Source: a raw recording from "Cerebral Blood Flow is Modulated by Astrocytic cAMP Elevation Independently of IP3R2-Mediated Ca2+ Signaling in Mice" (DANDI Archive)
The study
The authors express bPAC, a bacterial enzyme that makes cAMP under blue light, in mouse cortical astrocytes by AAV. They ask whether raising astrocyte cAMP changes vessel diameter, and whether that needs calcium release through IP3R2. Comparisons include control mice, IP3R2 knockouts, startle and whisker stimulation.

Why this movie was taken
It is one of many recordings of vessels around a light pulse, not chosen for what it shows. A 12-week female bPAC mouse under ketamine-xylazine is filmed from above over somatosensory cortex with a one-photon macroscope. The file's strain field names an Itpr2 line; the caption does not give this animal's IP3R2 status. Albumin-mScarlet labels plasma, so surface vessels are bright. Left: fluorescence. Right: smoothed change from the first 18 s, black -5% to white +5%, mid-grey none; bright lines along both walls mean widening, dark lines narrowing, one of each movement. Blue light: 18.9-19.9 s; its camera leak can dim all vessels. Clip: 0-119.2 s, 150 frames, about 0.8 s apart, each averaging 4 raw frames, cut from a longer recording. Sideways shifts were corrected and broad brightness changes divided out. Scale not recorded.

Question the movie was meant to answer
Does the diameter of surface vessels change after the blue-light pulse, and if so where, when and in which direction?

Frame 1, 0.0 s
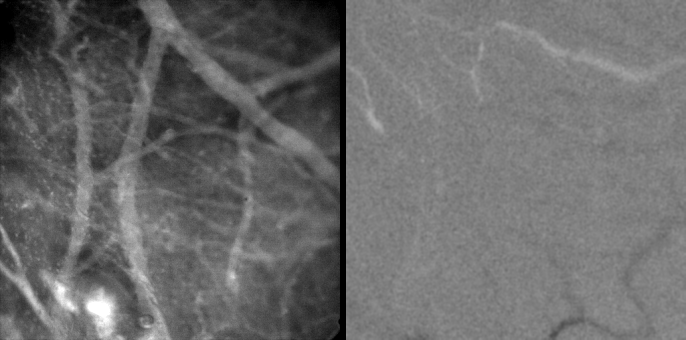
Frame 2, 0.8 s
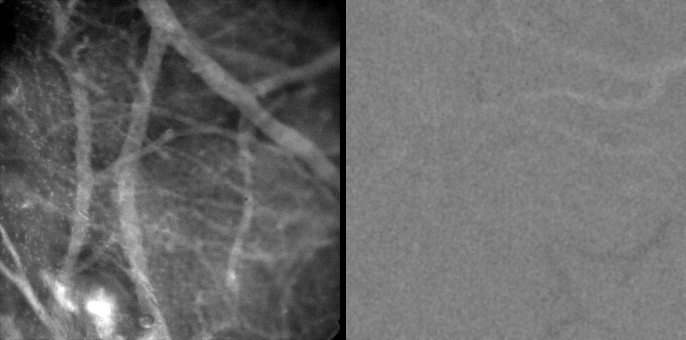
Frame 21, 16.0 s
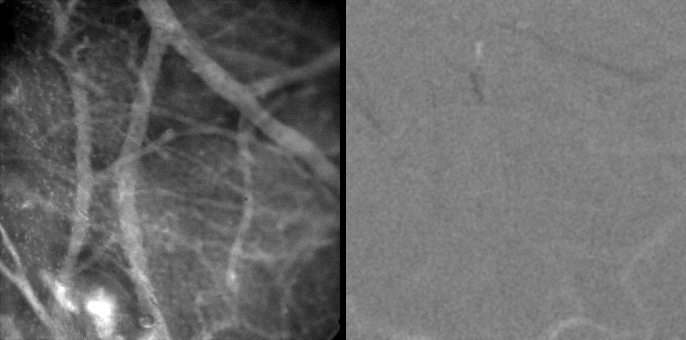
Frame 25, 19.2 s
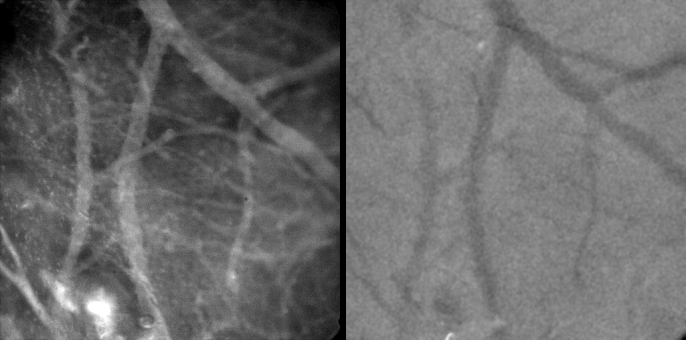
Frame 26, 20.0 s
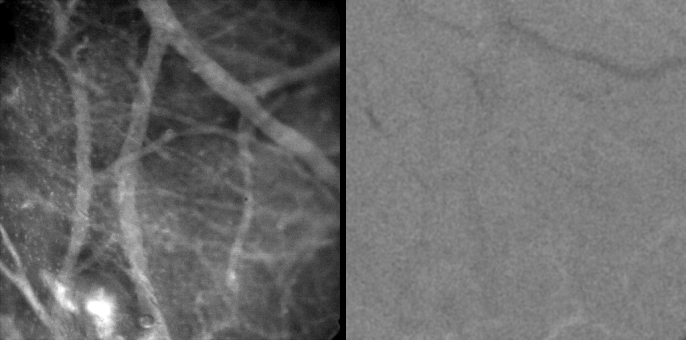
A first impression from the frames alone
One seesaw pattern seems to link far more vessels than the curved and far-left ones. Seen: when the far-left line is bright (3.2, 32.8, 33.6 s), the curved vessels are dark and thin vessels crossing beyond the middle trunk are dark too. When the curved vessels are strongly bright (45.6 s), the branch meeting the large trunk is faintly bright and the slender vessel is at its darkest. The wide trunks are largely spared. The crossing vessels sometimes brighten alone, as at 84.0 s. Inference: a single field-wide mode alternates between two vessel groups. The groups might be two vascular beds at different depths, such as dural and pial, filled in opposition by intracranial or venous pressure. Plasma and red-cell redistribution in one network, or residual tissue motion relative to the registered pial plane, are alternatives.

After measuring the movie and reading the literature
Faint vessels over the brain brighten in opposition
In one anaesthetised mouse, a web of faint vessels crossing the large brain-surface vessels changes brightness every few seconds, some branches brightening as others dim; one joining vessel carries both signals side by side, which may be two unmixed streams of blood or a tiny movement of the web.

A mouse under ketamine-xylazine was filmed through the skull with a red plasma label. The first reader saw faint vessels brighten and dim in opposition and proposed one field-wide seesaw, perhaps between two vascular beds.

The seesaw is real. With slow drift removed, the far-left line moves with a segment beside the middle trunk (r +0.73) and the slender vessel (+0.68), and against the curved corner vessels (-0.79). Shifted-time controls reach at most 0.32 and both halves agree. The named frames check out. The main pattern holds 18% of the fast variance, about three times its null, but widening of a pial trunk is a separate pattern, and the crossing vessels are only loosely tied in. The light pulse does not matter.

The two-bed idea fits poorly. Seeded maps draw what looks like one connected web across the big trunks, with the sign changing at junctions. In one joining vessel the signal is divided lengthwise, with opposite signs in 12 of 12 bins. The upper lane follows the far-left line (+0.60), the lower the right-hand limb (+0.81). Elsewhere the change mostly fills the vessel's width with one sign, as changing plasma content would. So I favour, at about 40%, blood of two compositions shared unequally at forks. That the web is dural is inference, and the cause of the switching is untested. The opposed groups switch within about 0.1 s of each other, so blood fronts simply travelling along are not shown.

The lanes have a serious rival, movement of the web against the registered brain surface. A common sideways slip, fitted with segments left out, predicts the sign in 13 of 16 segments, including all four of the joining vessel. It fails on size (r 0.17) and on time course (r 0.27 at best). A blur term also follows the seesaw (0.6), but regional blur estimates disagree, removing them leaves -0.74, and one blur-and-shift model explains 5% of the map. Slip cannot make the one-signed opposition elsewhere, but motion in depth might contribute. I give movement about 35%.

Opposed vessel clusters recur in 2 of 5 other movies, one the same mouse and one another. Two isolated flickering vessels in the control had no opposed partner. The split lane rests on one vessel in one movie.

Unequal red-cell sharing and skewed haematocrit across a branch are known from channels and models, and dural and pial vessels are known to differ. The source paper could not be read. This is a modest new case at best; faster raw frames, depth imaging and labelled red cells would decide between streams and slip.

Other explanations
1. Movement of the dural web against the registered pia, sideways, in depth or both: about 35%.
Sideways, for: fitted slip 0.08 px per SD, mostly along x; sign predicted in 13 of 16 held-out segments, including all 4 of the joining vessel, and the predicted size there is 0.04 of 0.05-0.08 px in three. Against: predicted and observed sizes correlate only 0.17 over segments, the predicted time course follows the joining vessel poorly (r -0.05 to 0.27), and slip cannot give the one-signed changes elsewhere.
Depth, for: zero lag; blur term 0.64 far-left and -0.62 corner; a free local blur-plus-shift fit explains 49% of the right-hand corner vessels, 31% of the middle segment, 12-24% elsewhere. Against: blur estimated separately in five tissue regions and on debris does not agree between them (|r| 0.16 or less) and tracks corner weakly (-0.06 to -0.34; far-left up to 0.45); removing the tissue regions' terms leaves far-left against corner at -0.74; one global model explains 5%.
2. True opposed calibre change in the web: about 10%; 5-10 px vessels cannot separate width from content.
3. Two beds, dural and pial, filling in opposition (first reader): about 8%. Against: both groups touch at junctions of one web, and pial trunk widening is a separate mode.
4. Processing: about 2% as the whole cause. Four-frame averaging and excerpting cannot make opposed thin lines (inference). Division by broad brightness may make the smooth opposite background near the corner. Registering on the pial plane can turn relative motion into apparent web movement, which is rival 1. Aliased slow breathing beats stay possible.
The remainder, about 5%, is unassigned.

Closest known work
Nearest: PMC4065105 (opened, passages read): in vitro bifurcating channels; haematocrit profiles skewed across a branch decide the next fork's share. Same lane-to-branch logic, but steady and in vitro. Left as new, if the reading is right: seconds-long opposed changes in a living web.
PMC6750893 (passages read): simulation plus in vivo cortical capillaries; red cells divide unequally at forks and the distribution seems to fluctuate around balance. Same mechanism class, other vessel type; says knowledge of temporal fluctuations is limited.
PMC4181491 (opened; Gao and Drew abstract): dural vessels mostly constrict while pial vessels dilate during running in awake mice. Differs: diameter, locomotion, dural against pial; here the opposition lies within one web under anaesthesia.
PMC10487464 (passages read): same laboratory and preparation (AAV8-P3-Alb-mScarlet, skull thinned until 'dural vessels are observable', macroscope); arteriole diameter, no antiphase flicker in the passages read.
PMC10944460 (passages read): 'two parallel venous streams' means two vessels, not lanes; not a match.
PMC7571285 (abstract only): red-cell partition in artificial networks after a local dilation.

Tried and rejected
Noise: rejected by circular-shift, tile-shift and held-out tests. Whole-frame registration shift: residual SD about 0.017 px, |r| with the traces at most 0.24. Frame brightness and sharpness correlated up to 0.79 with the traces, but these include the vessels themselves, so they were re-estimated off the network. Light-driven effect: rejected, same size before the pulse. Rigid slip of the web: not rejected (13 of 16 signs), but a poor fit in size and time; my earlier statement that neighbouring segments do not slip alike is withdrawn. Simple downstream travel in the main movie: not supported, lags mixed; in rec_16130144 two joined branches lag by 1-2 frames (peak r 0.64 against 0.14 at zero lag), so travel may occur there. Breathing or heartbeat could not be resolved at 0.8 s per frame; lag-1 autocorrelation 0.35-0.54 argues against white aliasing but not slow beats.

